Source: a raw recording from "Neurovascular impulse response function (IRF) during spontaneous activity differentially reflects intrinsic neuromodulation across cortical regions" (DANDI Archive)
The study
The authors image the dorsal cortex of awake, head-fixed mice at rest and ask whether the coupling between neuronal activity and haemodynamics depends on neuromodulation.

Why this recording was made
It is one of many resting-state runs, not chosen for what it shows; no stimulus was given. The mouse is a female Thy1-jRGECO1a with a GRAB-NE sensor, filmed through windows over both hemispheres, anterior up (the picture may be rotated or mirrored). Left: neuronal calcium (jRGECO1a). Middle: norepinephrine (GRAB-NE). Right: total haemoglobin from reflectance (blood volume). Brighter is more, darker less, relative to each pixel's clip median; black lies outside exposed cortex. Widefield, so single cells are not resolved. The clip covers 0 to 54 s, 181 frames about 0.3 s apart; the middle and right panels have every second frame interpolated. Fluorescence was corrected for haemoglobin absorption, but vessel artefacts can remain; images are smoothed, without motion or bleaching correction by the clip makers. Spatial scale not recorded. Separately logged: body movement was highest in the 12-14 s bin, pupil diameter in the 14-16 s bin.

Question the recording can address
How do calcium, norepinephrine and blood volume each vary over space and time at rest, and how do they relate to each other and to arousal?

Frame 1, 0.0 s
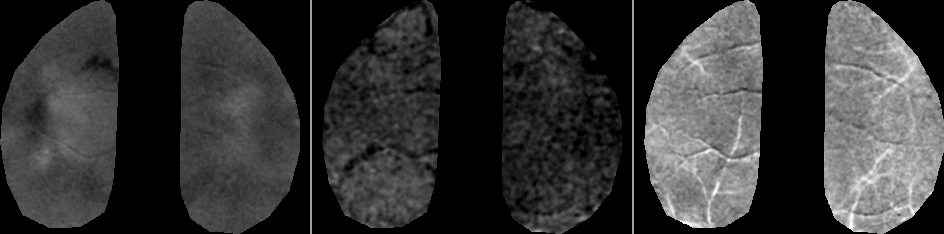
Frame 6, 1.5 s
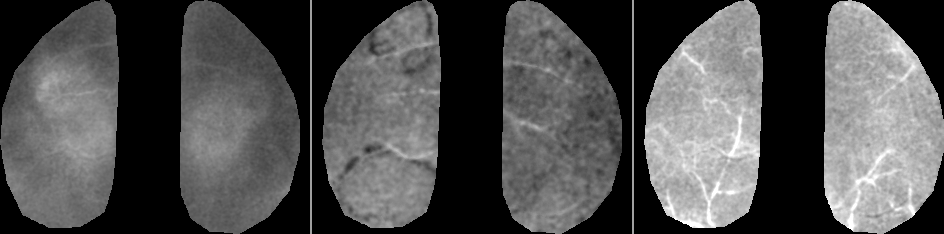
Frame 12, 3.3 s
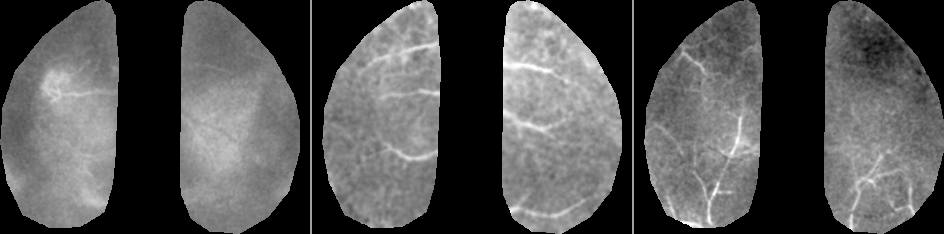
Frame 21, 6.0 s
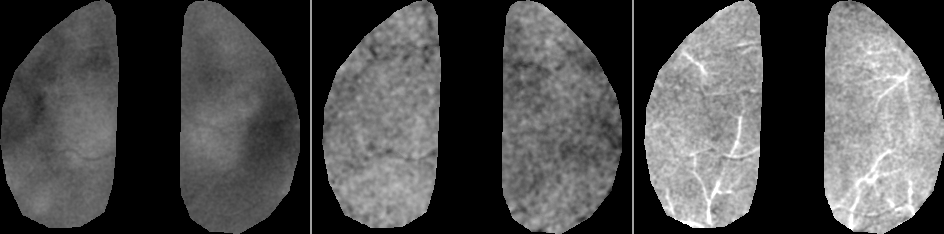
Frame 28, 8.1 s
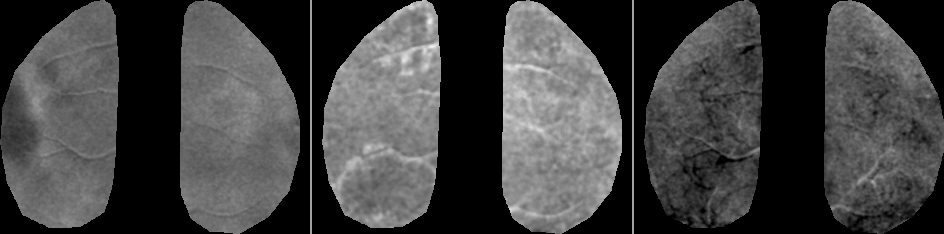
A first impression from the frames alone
Arteries hold a slow tone state that separates from tissue blood volume. Seen: up to about 16 s the posterior arterial branches are brighter than their own median, even when tissue is partly drained (4.5, 7.5 s). From about 21 s to at least 38 s the same branches are mostly dark or inconspicuous, even when tissue is full (31.8 s) or above its median (24.6 s). They are only partly bright again by 50.7 s. Full tissue at 6.0 and 31.8 s therefore goes with opposite arterial states. The notes mostly read dark branches as part of each drainage and do not describe this persistent switch. Inference: two processes may overlap. One would be a constriction lasting tens of seconds, beginning after the 13.8 s norepinephrine peak and outlasting it. The other would be fast tissue filling that does not need wide pial arteries, for example arteriolar, capillary, venous or pressure-driven filling. Much of the coupling may depend on which compartment is measured. Slow focus or position drift is the main rival.

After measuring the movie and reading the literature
Some brain-surface arteries change slowly, tissue blood quickly
In two recordings of one resting mouse, certain large surface arteries, mostly over the back of the cortex, stayed relatively full or empty of blood for tens of seconds while blood volume in the tissue beside them rose and fell every few seconds, but surface vessels in two other mice followed the fast changes more closely.

Missing or contrary evidence first. Vessel width was not measurable, the norepinephrine test is significant in only one of two clips, and no second animal clearly repeats the pattern.

What is seen is solid within one mouse. All nine traced arterial segments (seven posterior, two anterior) carry extra haemoglobin for the first 7 s, relative to tissue beside them, and a deficit from 21 to 38 s; six vein segments do not. The mean goes from +1.01 to -0.34 uM. All nine exceed 200 random tissue segments given the same centre selection. Profiles are symmetric and motion estimated from veins explains under a tenth of the change.

Three parts of the first reading change. The switch starts at 7-8 s, before the 13.8 s norepinephrine peak, and has a second step near 16-19 s. Arteries do not leave tissue altogether: low-passed, they agree (r 0.86, p 0.028; r 0.95, p 0.013 without the first 9 s). They part at the fast scale, where tissue swings of about 2 uM move the artery excess a tenth as much, weakly but not zero. And it is no general rule: five other branches of the same mouse have higher fast gains, 0.15-0.25.

In the five other movies, the same mouse repeats the pattern (8 of 8 transferred segments fall after its norepinephrine surge; slow r 0.86, p 0.007). Vessels in mice 718 and 307 follow fast tissue changes with gain about 0.3; mouse 842 is weak and 879 untestable.

Could processing produce it? Median subtraction sets the zero, so "bright" and "dark" are only relative to a 54 s excerpt of a 10-minute run. Tracing on an early-minus-late map inflates the size. Smoothing and 0.6 s sampling act on arteries and tissue alike and cannot make only arteries slow. Non-linear haemoglobin estimation in thick vessels remains possible.

Cause is untested. Slow change of arterial calibre is likeliest; arteries lose blood fastest 2-4 s after high norepinephrine (r -0.54, p 0.19; r -0.58, p 0.002), but spontaneous vasomotion is about as likely a driver. The nearest paper opened, PMC7758068, already shows slow, arousal-linked arteriole changes; the record's abstract already names noradrenergic vasoconstriction. What is left as new is modest: in one mouse, particular pial trees carry the slow part of blood volume and little of the fast. Measured widths over full runs in several mice would decide it.

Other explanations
1. Ordinary slow vasomotion not driven by norepinephrine: about 40% as main driver. For: first drop precedes the main surge; main-movie norepinephrine test non-significant; slow and vessel-autonomous arteriolar fluctuations are published. Against: similar post-arousal darkening in the repeat clip.
2. Recovery from a drowsy, dilated state: about 15%, overlaps the arousal account. For: large arteriolar dilation in sleep. Against: pupil was 32-36% from 2 to 12 s, above the recording median. No EEG in this mouse.
3. Focus, position or camera drift: under 5%. For: there is real frame-to-frame motion, and a mixed motion component has a slow part correlated -0.81 with the artery trace; three vein proxies have slow correlations of 0.6-0.7 in size, with opposite signs. Against: predicted motion contribution is under 10% and artery profiles are symmetric.
4. Non-linear haemoglobin estimate in thick vessels: about 10-15% for the low fast gain. Against: the same vessels show about 1.3 uM slow change and a fast drop at 7-8 s.
5. Regional or individual difference, not an artery-versus-tissue rule: likely part of the answer, about 60%. Four of 5 mid-cortical and lateral branches brighten with tissue at 11-16 s; all 5 have fast gains 0.15-0.25, and vessels in mice 718 and 307 reach about 0.3.

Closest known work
Nearest: PMC7758068 (opened). Same: pial arteriole diameter and blood volume in un-anesthetized mice, low-frequency-dominated arteriole spectra, slow dilation over tens of seconds (in REM sleep), arousal dependence. Differs: no artery-minus-tissue split by time scale in the passages read, no norepinephrine sensor. Left as new: in one mouse, the fast tissue swings are nearly missing from particular pial trees.
PMC7556878 (opened): spontaneous arteriole fluctuations persist under neuronal silencing; no tissue comparison seen.
PMC12604857 (opened): says arterial changes closely mirror total haemoglobin (stimulus-evoked), and cites norepinephrine as a vasoconstrictor; differs from the fast-scale split here.
PMC11931294 (opened): splits artery, vein and parenchyma around locomotion; event averages, emphasis on veins.
PMC12516802 (opened): review of locus coeruleus and vessels.
PMC11177117 (opened): jRGECO1a/GRAB widefield with 525/625 nm reflectance; no slow arterial state in passages read.
PMC3100929 and PMC4262544 could not be opened.

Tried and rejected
- Constriction beginning after the 13.8 s norepinephrine peak: rejected.
- Complete separation from tissue: rejected at slow scales.
- A rule for all arteries or all mice: rejected.
- Arteries wholly blind to fast swings: rejected, 5 of 9 segments exceed the null fast gain.
- Artery excess as a leaky integral of tissue: best r 0.65.
- Zero-lag norepinephrine coupling: r about 0.04. Leaky norepinephrine integral reaches -0.66 after 9 s, with too few independent cycles to judge.
- Random-segment selection as sole cause: rejected, 9 of 9 exceed all 200 controls.
- Focus or position drift: rejected.

